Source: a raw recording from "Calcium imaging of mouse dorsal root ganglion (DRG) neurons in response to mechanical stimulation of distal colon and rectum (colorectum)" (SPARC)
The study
The colorectum, spinal nerves and attached T12 to S1 ganglia are kept alive ex vivo in 32–34°C Krebs solution. VGLUT2 sensory neurons express GCaMP6f (brighter when calcium rises). The authors apply distension, fluid shear along the lining and chemicals to the colorectum, to characterise its afferents and map their cell bodies among ganglia.

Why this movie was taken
It is one of many recordings in that survey; nobody chose it for what it shows. It films the L6 ganglion of a male mouse, 18.7 weeks, zymosan group (treatment not explained). The file name suggests graded distension (15 to 60 mmHg); onset times are not recorded. Only a small share of a ganglion's neurons serve the colon. Top: widefield fluorescence, reduced in size. Bottom: same field, aligned, each spot's rise over baseline relative to its surroundings (black none, white 8%), lightly smoothed; it hides field-wide changes, and focus shifts, movement or debris can light it up. 175 frames, one in 12 of 2100, so brief events can be missed. No time stamps; complete recordings last about 30 to 35 s. Scale not recorded.

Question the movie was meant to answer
Do any neurons in this ganglion change their calcium signal during the recording, and if so which, when and for how long?

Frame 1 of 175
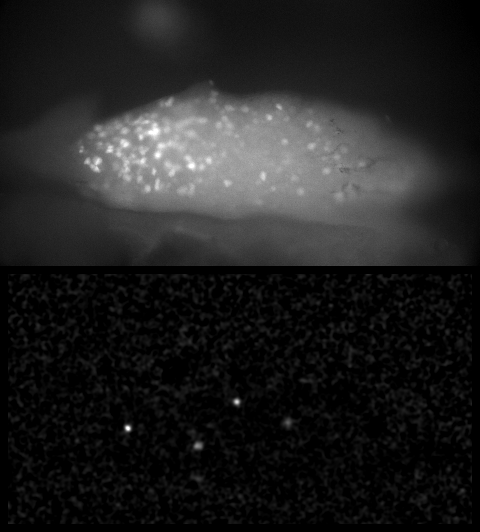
The L6 ganglion holds the cell bodies of sensory neurons, each with one axon branch running to the periphery and another toward the spinal cord. Those serving the colorectum have endings in its wall, where stretch opens mechanically gated channels. If the depolarisation triggers spikes, they travel along the axon and can invade the soma, where voltage-gated calcium channels open and calcium binds GCaMP6f. Calcium clears more slowly than a spike lasts, so the soma reports recent firing. The experiment probably distends the colorectum in steps to ask which neurons respond; most cells here should supply other tissues and stay silent.

At the start, many neurons glow at rest, densely packed toward one end of the ganglion and sparser elsewhere. That brightness mainly reflects GCaMP6f level, resting calcium and depth, so it does not identify active cells. Four scattered neurons already stand above their own baselines, one within the dense cluster and three toward mid-ganglion, with a fifth, fainter candidate. They may be firing spontaneously or still clearing calcium from earlier activity; a stimulus already under way is also possible. One frame cannot separate these from slow, cell-specific bleaching. The other neurons show no distinct rise, so any activity is sparse.

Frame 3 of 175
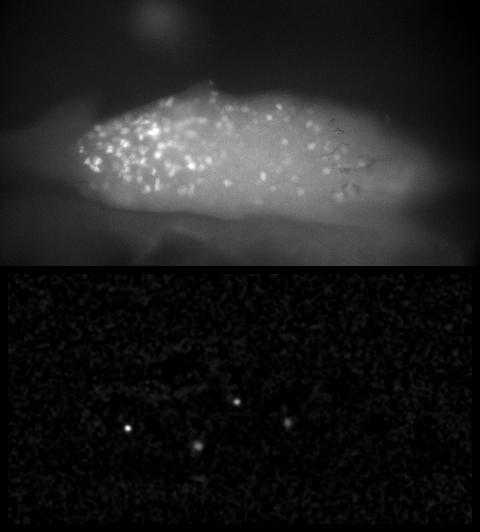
The same four neurons keep their calcium signal raised and no new neuron joins them, so the ganglion's state has hardly changed over roughly 0.4 s (estimated from the typical recording length). Each signal stays on the same soma across consecutive frames, which argues against random noise.

The neuron in the dense cluster remains strongest, although it is near the top of the display, where a small decline could be hidden. Two of the mid-ganglion neurons look slightly dimmer, while the weakest of the four holds steady. This would fit somata pumping out calcium after earlier spikes, but the change is too small to call a decay. Continued low-rate firing could also hold calcium up, since GCaMP6f would blur closely spaced spikes together, and slow bleaching is still possible. The fifth candidate is now barely above its surroundings and should not be counted as active. Nothing here suggests a stimulus recruiting neurons in this interval.

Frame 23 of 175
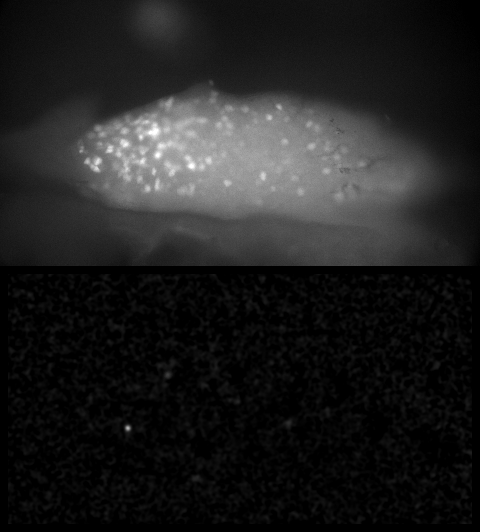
Three of the four active neurons return toward baseline over about 4 s (estimated), so their calcium rises were probably the tail of earlier firing, cleared by membrane and ER pumps and mitochondrial uptake once spiking stopped or slowed. They recover at different rates. The broad, diffuse mid-ganglion signal, perhaps a deeper soma, holds for about 1 s, then is nearly lost by about 3 s. The neuron furthest from the dense cluster fades with a short rebound, and the small one between them declines more gradually. These separate time courses make slow bleaching less likely for these three. The neuron in the dense cluster stays clearly raised, so it may still be firing or clearing a larger load.

Meanwhile a soma at the cluster's upper edge becomes active. Its raw fluorescence climbs steadily over about 3 s, by roughly 15%, far more than the faint spot in the rise display suggests, and the tissue is still throughout. Such a slow ramp fits sustained firing. A dim soma midway along the upper edge also waxes and wanes by a few percent. These changes have no common onset, so they look spontaneous, and nothing yet marks a stimulus.

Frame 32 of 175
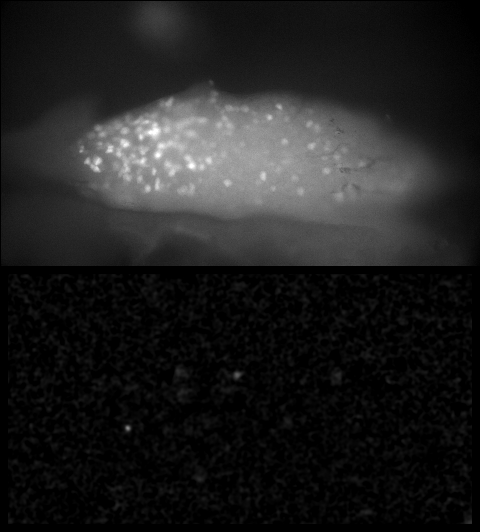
A neuron probably begins a strong bout of firing at the end of this interval. After about 1.5 s (estimated) with no new recruitment, a compact signal appears near the ganglion's upper edge, midway along, and strengthens over the last two sampled frames. Spikes invading the soma would open voltage-gated calcium channels and produce a quick rise like this, unlike the slow declines and the slow ramp seen so far. The signal sits on a dim soma between two brighter ones that look steady, which argues against movement as its cause.

Fainter, broader patches rise with it, beside the dense cluster and toward the sparse end. They could be deeper neurons blurred by overlying tissue, but the ganglion shifts slightly at the same moment, so they are more safely read as movement. A shift and a calcium rise starting together would fit a stimulus such as distension, which both pulls on the nerves and excites their endings.

The dense-cluster neuron dims gradually but stays raised, consistent with calcium clearance outpacing entry. The soma at the cluster's upper edge keeps most of its raw brightness, then dips as the tissue shifts, although the rise display shows almost nothing there.

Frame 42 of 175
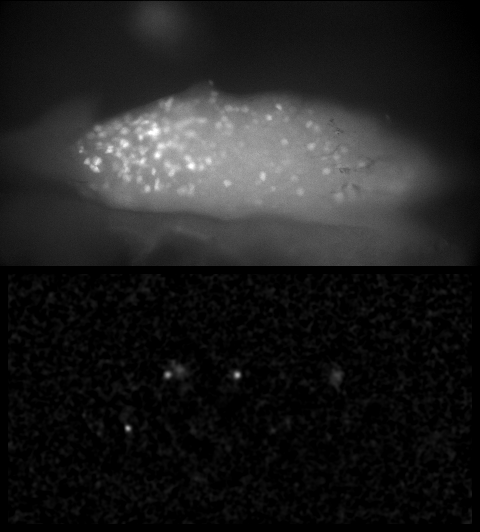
Recruitment now looks real. The neuron midway along the upper edge keeps its signal on one compact soma, peaking within about 1 s (estimated) at roughly 10% above its resting fluorescence and then easing slightly, as if spikes brought calcium in faster than it could be cleared before firing slowed. The soma at the cluster's upper edge, whose calcium was already raised, dips and then brightens strongly about 0.5 s after that peak, so it adds to earlier activity and is not newly recruited. The original dense-cluster neuron dims, then brightens again, so it probably fires anew; simple clearance cannot explain that rise.

These staggered changes would fit a stimulus such as distension acting on cells with different thresholds, but the cluster-edge and dense-cluster neurons were active beforehand, so independent spontaneous firing is as likely for them. The broad patches beside the cluster-edge soma and toward the sparse end persist, which a lasting shift would produce; the latter lies near debris. A small spot beside it flares briefly and fades, so it remains only a candidate. Most neurons stay silent.

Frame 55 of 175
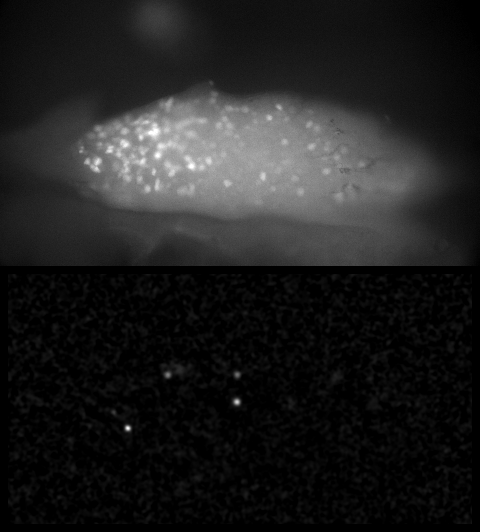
A neuron seen active at the start fires again while the upper-edge response wanes, so activity passes among a few cells without spreading through the population. The small mid-ganglion soma, just inward from the upper-edge neuron, had cleared its calcium several seconds ago and now brightens progressively over about 1.5 s (estimated), still rising at the end. Such a ramp fits a spike train delivering calcium faster than the soma clears it. The upper-edge neuron loses about half its signal, then rebounds briefly before fading again, as expected if firing adapts and a few more spikes follow. The neuron at the cluster's edge stays high, easing only slightly.

The dense-cluster neuron climbs again and stays high, strengthening the case for renewed firing. A small neighbour rises for about 1.5 s and then loses about half of that gain, probably a short burst, although light scattered from that bright soma could contribute.

A held stimulus could explain the upper-edge neuron's early peak and decline through adaptation. The other cells follow no common time course, so independent firing fits them better. Both broad patches weaken, compatible with movement settling.

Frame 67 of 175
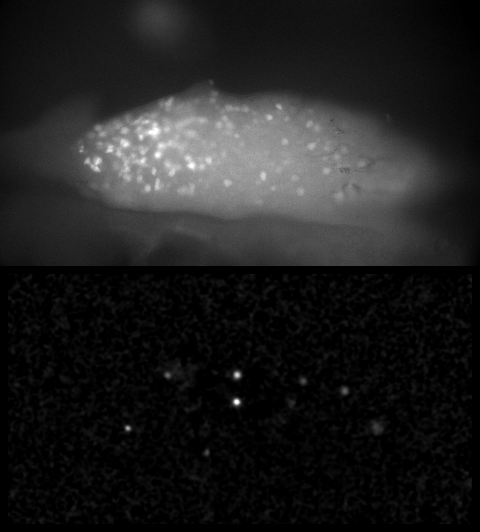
Several neurons now become active almost together, the best sign so far of a shared input. The upper-edge neuron clears its calcium to baseline, stays quiet for about 1 s (estimated), then brightens abruptly and is still climbing, about 6 s after its first onset. Within the same sampled step, a compact signal and a broad patch appear toward the sparse end; about 0.4 s later a fainter spot joins between them and the upper-edge neuron, and a small one near the lower side of mid-ganglion.

In earlier work with this kind of preparation, the colorectum was distended in 5 s steps of 15, 30, 45 and 60 mmHg [PMC6513768]. A new pressure step would explain both the interval and the clustered onsets, although a colon contraction could too. The tissue also shifts at this moment, and the two sparse-end signals lie near debris, so the broad patch in particular could be movement. The last two spots need to persist before counting.

The mid-ganglion neuron stays strongly raised throughout, suggesting sustained firing, and the cluster-edge neuron stays high, while the dense-cluster neuron declines. Their activity does not follow the new onset, so it probably has a different cause.

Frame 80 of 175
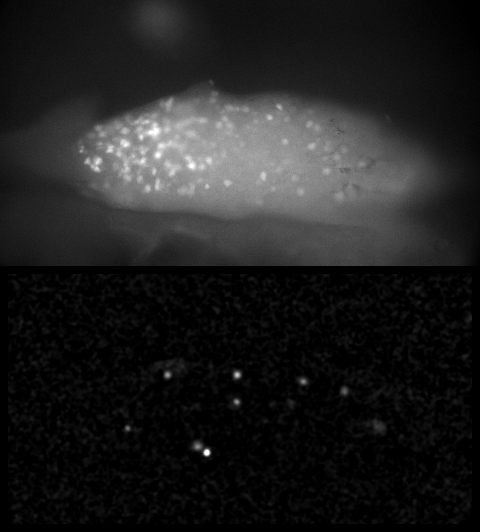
The small neuron near the lower side of mid-ganglion proves to be a real, strong responder. Its calcium climbs for about 1.5 s (estimated) to the display ceiling and stays there, and the soma now stands out in the raw fluorescence, so it is probably firing a sustained train. About 0.5 s into this strong phase, an adjacent, softer signal appears and keeps growing. It lies where a diffuse neuron was active at the start, and its delay also favours a second neuron over scattered light. The pair may share an input; in other work, colonic inflammation increases gap-junction coupling among the satellite glia that wrap DRG neurons and raises neuronal excitability [PMC4602093], but nothing here tests that.

The neuron between the upper-edge cell and the sparse end holds a weak signal, jumps abruptly, then eases, suggesting a short burst. The upper-edge neuron and the compact sparse-end signal stay raised on a plateau, as a held distension would produce. The cluster-edge neuron remains high and brightens slightly, while the mid-ganglion and dense-cluster neurons decline as clearance outpaces entry. The responder's rise began just after the shared onset, which would suit a higher-threshold cell, but coincidence is possible.

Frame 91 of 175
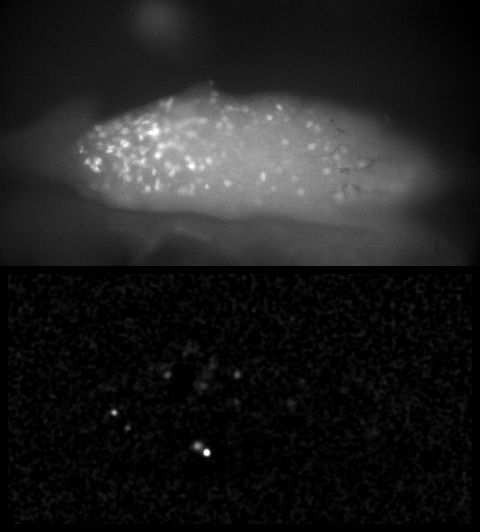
Activity now narrows to a few neurons as the shared response ends. The upper-edge neuron and the compact sparse-end signal hold for most of the interval, then fall together, about 5 s (estimated) after they rose, which fits the release of a distension step. The neuron between them dims, brightens again within about 0.6 s, then fades to baseline, which suggests a second short burst. The mid-ganglion neuron declines steadily, on its own schedule.

The strong lower mid-ganglion responder stays at the display ceiling for about 2 s and its neighbour holds its rise, so both probably keep firing past the end of the shared response, although slow clearance of a large load could contribute. In the dense cluster, the small soma beside the original responder, which gave a brief burst earlier, fires again and climbs gradually. The cluster-edge neuron eases only a little in raw fluorescence.

The broad sparse-end patch disappears just as diffuse patches and a dark gap appear beside the dense cluster. Such paired changes mark a tissue shift, which could itself follow a change in colon pressure. It can explain the patches, but the compact upper-edge soma falls because its calcium does.

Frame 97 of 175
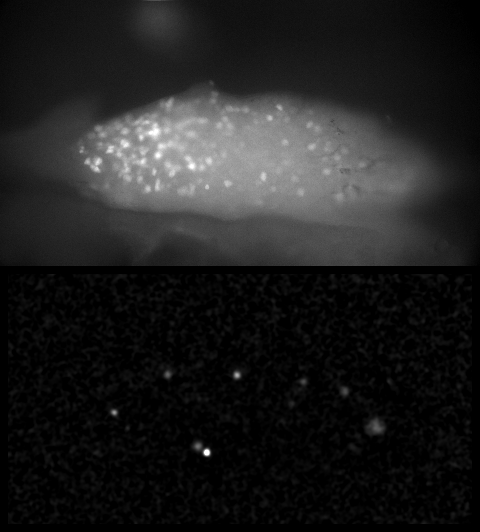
The upper-edge neuron begins another bout of firing, again alongside the sparse-end signals. Its calcium falls over about 0.6 s (estimated), most of the way to rest, then rises abruptly and is still climbing. A broad sparse-end patch starts faintly one sampled frame earlier, and a compact signal and a weaker spot nearer mid-ganglion join with the neuron's onset. Similar groupings arose about 6 and 12 s before, so the recurrence makes independent firing unlikely for this group. Repeated pressure steps are the simplest driver; rhythmic colon contractions are an alternative. The patches and dark gap beside the cluster fade just beforehand, so the tissue shifts at the same moment. That makes the broad patch doubtful, but the upper-edge neuron gains about 10% on one small soma, too much for shifts well under its own width.

The lower mid-ganglion responder stays at the display ceiling without following this rhythm, while its neighbour dims slightly. The mid-ganglion neuron and the original dense-cluster neuron return nearly to baseline as calcium clearance wins. The dense-cluster neuron's smaller neighbour eases but stays clearly raised.

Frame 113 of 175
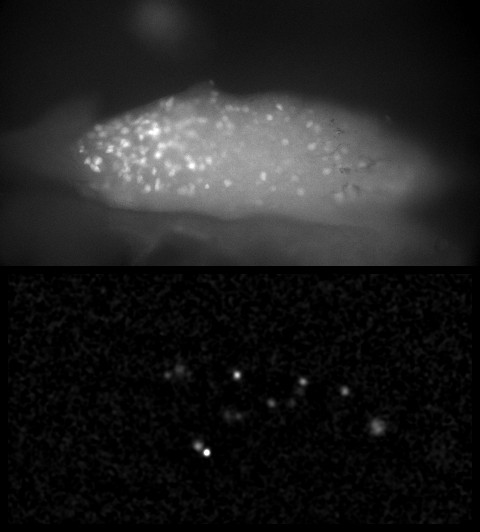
The active set changes again: the smaller dense-cluster neuron restores its calcium while two neurons toward the sparse half probably start firing. That soma, neighbour to the original dense-cluster responder, fades over about 2.5 s (estimated) and is nearly lost by the end, so its firing has slowed or stopped enough for pumps to win. The original responder is already near baseline. The upper-edge neuron peaks within about 0.5 s and then holds its rise on one compact soma, so repeated spikes probably maintain this bout.

The neuron between it and the sparse end stays weak and diffuse for most of the interval, then sharpens and brightens late. Another compact signal just inward from it strengthens at the same time. Their late onset within a bout already under way could reflect slower recruitment or a higher threshold, or independent firing.

Both sparse-end signals persist, the compact one as a steady plateau like the upper-edge neuron's. The patch beside the cluster-edge neuron also persists and is probably tissue shift. The cluster-edge neuron itself dips by about a third in raw fluorescence and then recovers, although the rise display shows it vanishing. The lower mid-ganglion pair stays active, the brighter cell still at the ceiling.

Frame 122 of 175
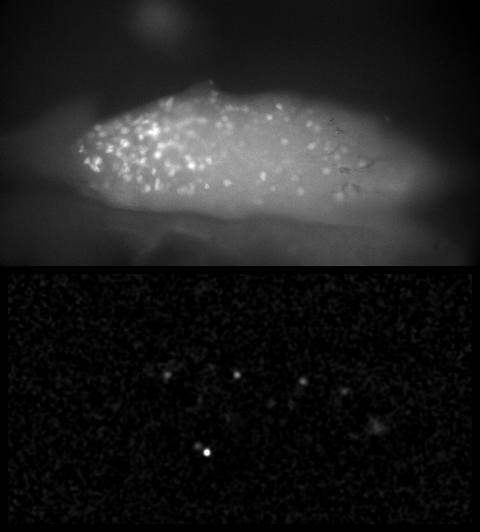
The ganglion's third round of shared activity is winding down: several neurons clear calcium faster than it enters, so their firing has probably slowed or stopped. The upper-edge neuron declines gradually over about 1.7 s (estimated) but stays raised. Both sparse-end signals and the soma inward from them hold for about 1 s, then drop together. The neuron between the upper edge and the sparse end dips, brightens again about midway, then eases, which suggests a brief renewed burst.

This bout has lasted about 5 s, much like the previous one. That matches the 5 s distension steps used with this kind of preparation in earlier work [PMC6513768], and a flat plateau ending in a joint fall suits a held pressure better than the swell of a colon contraction. A faint dark area may be returning beside the dense cluster, as it did at the last collapse, so the tissue again shifts as the response ends and could sharpen the drop of the softer signals.

The cluster-edge neuron moves the other way, brightening modestly as the patch beside it fades. The lower mid-ganglion responder remains at the display ceiling while its neighbour fades, so the pair's activity is separating, further evidence for two neurons.

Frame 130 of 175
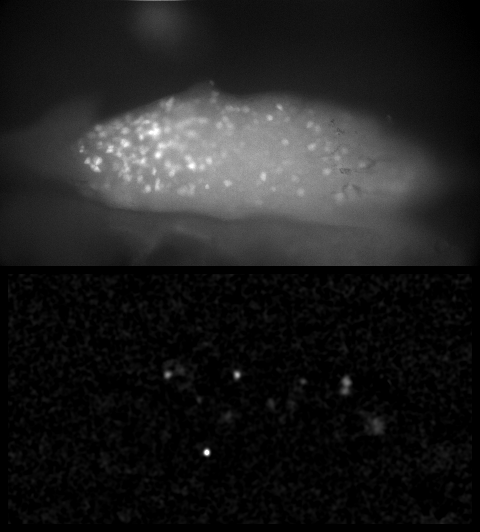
The ganglion completes the collapse of its third round and starts a fourth, about 6 s (estimated) after the last onset. The upper-edge neuron falls to roughly a third of its plateau, so its calcium is not quite cleared, then brightens abruptly within about 0.5 s. The sparse-end patch and the weaker neuron between them return with it, while the compact sparse-end signal comes back as two adjoining spots.

Such regular rounds of about 5 s on and 1 s off fit repeated distension steps, each reopening mechanically gated channels in the same endings. The dark gap beside the dense cluster deepens during the pause and vanishes as the signals return, so the ganglion also moves with each round, as a colon pulling on its nerves would cause. Movement can create the soft patches, and perhaps the second spot. It cannot explain the upper-edge neuron, whose compact soma brightens by several times the change a sub-soma shift produces in resting neurons.

The lower mid-ganglion responder ignores the cycle and stays at the display ceiling, although its raw brightness starts to ease. Its neighbour fades away, consistent with calcium clearance. The cluster-edge neuron stays raised throughout.

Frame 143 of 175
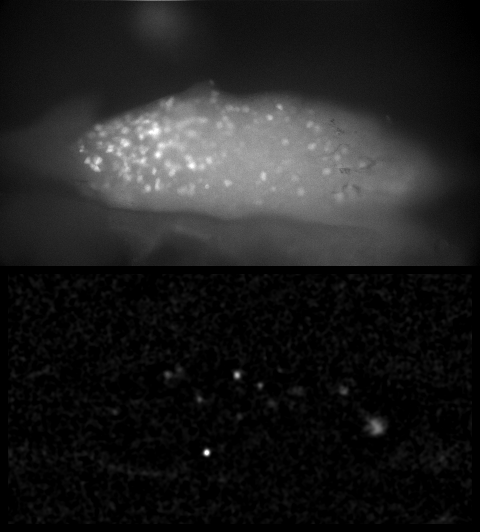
The fourth round continues, and the upper-edge neuron again behaves like an afferent under a held stimulus. It brightens slightly over the first 0.5 s (estimated), then stays raised for nearly 2 s on one compact soma, as repeated spikes balancing calcium clearance would produce. Of the two adjoining sparse-end spots, one fades within about 1.3 s; the other persists, peaks late and then dims. The broad patch beyond them strengthens, but a faint streak developing along the ganglion's lower border shows slow tissue drift, and debris makes this end vulnerable to it, so the patch is not safely a neuron.

The cluster-edge neuron eases by about a third on the rise display and less in raw fluorescence, so it probably keeps firing at a lower rate. Beside the upper-edge neuron, a small spot appears about 1.5 s in and stays with small fluctuations: possibly a weak, brief burst. The small dense-cluster soma brightens faintly for about 2 s, though drift can mimic this among such crowded bright cells. The lower mid-ganglion responder stays at the display ceiling, but its raw rise has slipped to about three quarters of its peak, so its firing has slowed or calcium clearance is gaining. Most other neurons show no distinct rise.

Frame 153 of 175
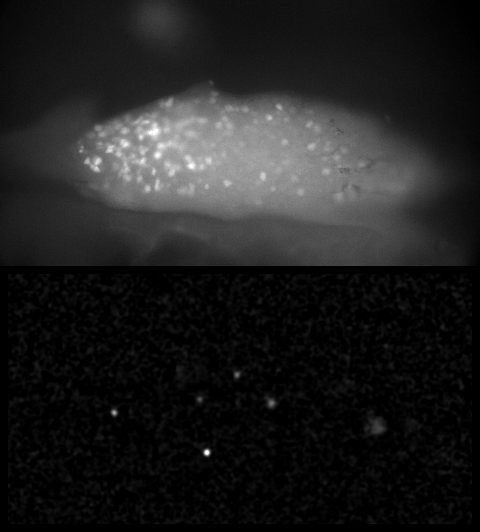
The ganglion's fourth round begins to end while other neurons change on their own schedule. The upper-edge neuron holds until about the last second (estimated), then dims by roughly a third as pumps begin to outpace calcium entry. The compact sparse-end signal blurs and disappears, and the broad patch beyond it weakens late. That puts this bout at about 5 s, like the last two. The neuron between them flares once for about 1 s, another short burst. The border streak fades too, so tissue drift is still changing.

A soma inward from the upper-edge neuron on its sparse-end side rises over about 1 s and then levels off, which suggests a spike train late in the round, as it also produced in the third. In the dense cluster, the smaller soma climbs from weak to a clear compact signal, though part of this may be drift, which alters many crowded cells there. A third, on the dense-cluster side, brightens weakly, then eases.

The cluster-edge neuron, raised for most of the recording so far, loses much of its remaining signal, probably because its firing slows and pumps remove calcium. The small spot beside the upper-edge neuron fades away, so it was brief. The lower mid-ganglion responder remains at the display ceiling.

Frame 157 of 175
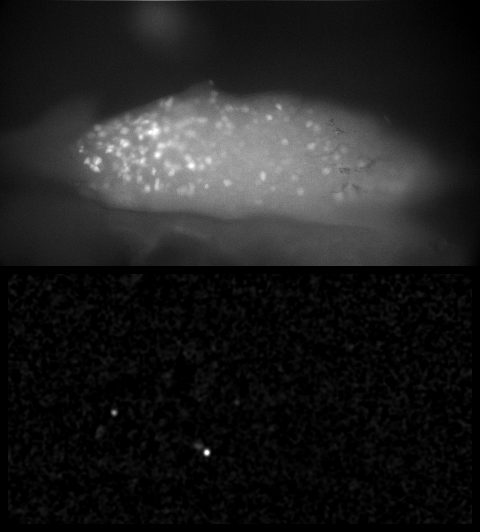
The ganglion falls nearly silent as its fourth round ends. Over about 0.6 s (estimated), the upper-edge neuron dims to about a third of its plateau, and the soma inward from it on the sparse-end side fades with it, as calcium clears once spikes stop. Their joint fall suits the release of a shared stimulus. The broad sparse-end patch and the weak dense-cluster-side signal also go, while faint patches and a dark gap return beside the cluster, so the tissue shifts as it did when earlier rounds ended. Movement may account for these softer changes.

Three signals do not follow the cycle. The dense-cluster soma stays raised, dimming only modestly; the cluster-edge neuron partly brightens again, perhaps helped by the shift; and the lower mid-ganglion responder remains at the display ceiling. Beside the responder, its neighbour's soft signal returns and persists, probably renewed firing, because it sits on the same soma as before. A small spot at the mid-ganglion neuron's place shows weakly, too faint to count.

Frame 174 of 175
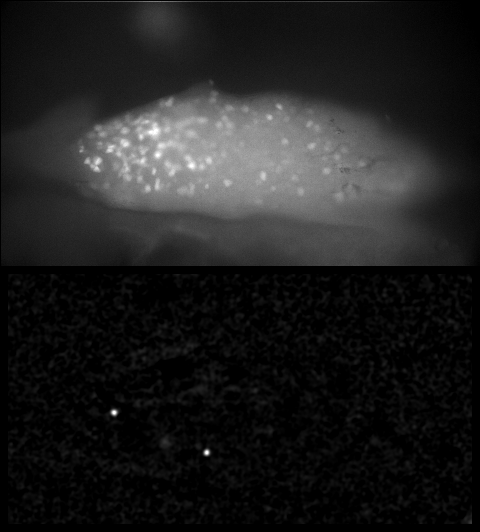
The ganglion ends with two compact neurons clearly active, and the rounds of shared firing stop at four. The upper-edge neuron finishes clearing its calcium within about 1 s (estimated), and neither it nor the sparse-end group returns, although a fifth round would have been due early in this interval. Four rounds of about 5 s match the four pressures, 15, 30, 45 and 60 mmHg, used with this kind of preparation in earlier work [PMC6513768], so the stimulus series has probably simply ended. The dark gap beside the cluster persists, as expected if the ganglion rests in its unstimulated position.

The dense-cluster soma dims at first, brightens within about 0.6 s and then keeps climbing. A small tissue shift coincides with the jump, but the continued climb afterwards points to renewed firing, independent of the rounds. The soft neighbour of the lower mid-ganglion responder rises for about 1 s, then fades as calcium clears, suggesting a short burst. The responder is still at the display ceiling, but its raw rise has sunk to about 60% of its peak, so it fires less or is slowly clearing a large load. The cluster-edge neuron returns to its starting level. A faint, diffuse patch between the two active cells may be tissue shift.

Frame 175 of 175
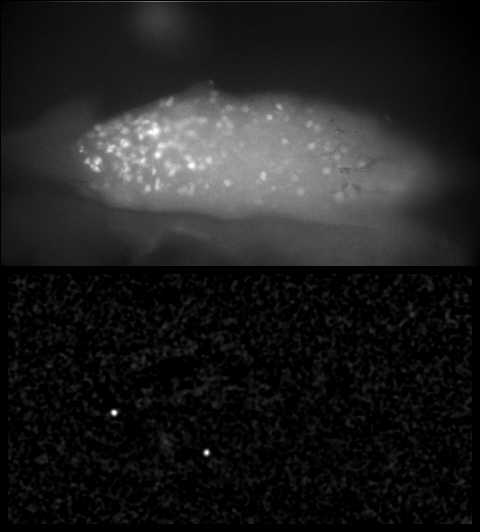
The ganglion's activity hardly changes in this last sampled step of about 0.2 s (estimated). The dense-cluster soma and the lower mid-ganglion responder both keep their calcium raised, so neither had returned to baseline when recording stopped, and their full durations are unknown. The diffuse patch between them sinks toward background, so it should not count as a neuron. The upper-edge neuron and sparse-end group stay silent, and the dark gap beside the cluster persists.

Over the whole recording, a small minority of neurons changed their calcium, in two ways. The upper-edge neuron, with the weaker compact sparse-end soma in the later rounds, fired in bouts of about 5 s repeating every 6 s, which is the signature expected of afferents driven by stepped distension. The lower mid-ganglion responder rose once and declined slowly, and the cluster-edge neuron stayed raised for most of the recording, while somata in the dense cluster and mid-ganglion fired in bouts of a few seconds; none of these kept the rhythm, so they were probably spontaneous or indirectly driven. The broad patches remain doubtful because the tissue moved with each round. Without the pressure record, the upper-edge neuron is the best candidate for a colorectal afferent, not a proven one.

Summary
DRG neurons carry sensory spikes from the periphery toward the spinal cord. When spikes invade the soma, voltage-gated channels admit calcium, GCaMP6f brightens, and pumps and mitochondria then clear it. Times are estimates.

Four neurons were raised at the start; three recovered over about 4 s, while a soma at the dense cluster's upper edge climbed slowly. From about 6 s the upper-edge neuron fired in four rounds, starting near 6, 12, 18 and 24 s, each lasting about 5 s with pauses of about 1 s; a compact sparse-end soma joined the last three. No fifth round came. Other somata kept no such rhythm. The small mid-ganglion neuron, active at the start, fired again from about 9 s for several seconds. Near 12 to 13 s a small lower mid-ganglion neuron rose strongly and stayed raised to the end, slowly losing about 40% of its peak. Two dense-cluster somata fired at different times: the original one early, and its smaller neighbour briefly near 9 s, from about 15 s, and strongly at the end. Most neurons showed no distinct rise.

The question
Yes, a small minority changed their calcium. Two patterns stand out. The upper-edge neuron follows a clock: four bouts, each 10 to 12% above rest. Earlier work with this kind of preparation distended the colorectum in 5 s steps of 15, 30, 45 and 60 mmHg [PMC6513768], so these bouts probably mark the steps, and this is the best candidate for a colorectal afferent. The compact sparse-end soma, about 4 to 5% and absent from the first round, is a weaker one. The others are off that clock: the lower mid-ganglion responder (from about 12 s to the end), the cluster-edge neuron (raised from about 2 to 28 s, though the rise display hides much of this), the two dense-cluster somata, the mid-ganglion neuron and the responder's soft neighbour. The broad patches are probably movement. Pressures were not recorded, so thresholds cannot be assigned.

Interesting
1. The upper-edge neuron's rounds are calcium, not movement. The ganglion does shift at each round, but by less than a soma's width, the neuron's rise survives allowing for shift and blur, and most other resting somata show no comparable rhythm. In a companion recording of the same ganglion during flow along the lining, the same soma rises once and stays raised for most of about 20 s, then clears. A cell answering both distension and shear would resemble the muscular-mucosal class of that earlier work. Confidence is high for the rounds, moderate for the class. A synchronised pressure record would test it.

2. The upper-edge neuron peaks early and fades during its first bout, but holds a plateau in the next three. If pressure rose with each step, this could be adaptation to weak stretch giving way to sustained firing at stronger stretch. GCaMP6f saturation or a changed stimulus could look similar. Repeating the steps in reverse order would separate these.

3. The lower mid-ganglion responder starts within about half a second of the second round yet outlasts all the stimuli. It may be a higher-threshold afferent with long afterdischarge, or a spontaneously active cell that happened to start then. It stays flat in the companion flow recording, which does not decide between them. Its soft neighbour was already active before it rose, so they are probably two cells; coupling remains a guess. Repeated distension with electrical recording would test this.

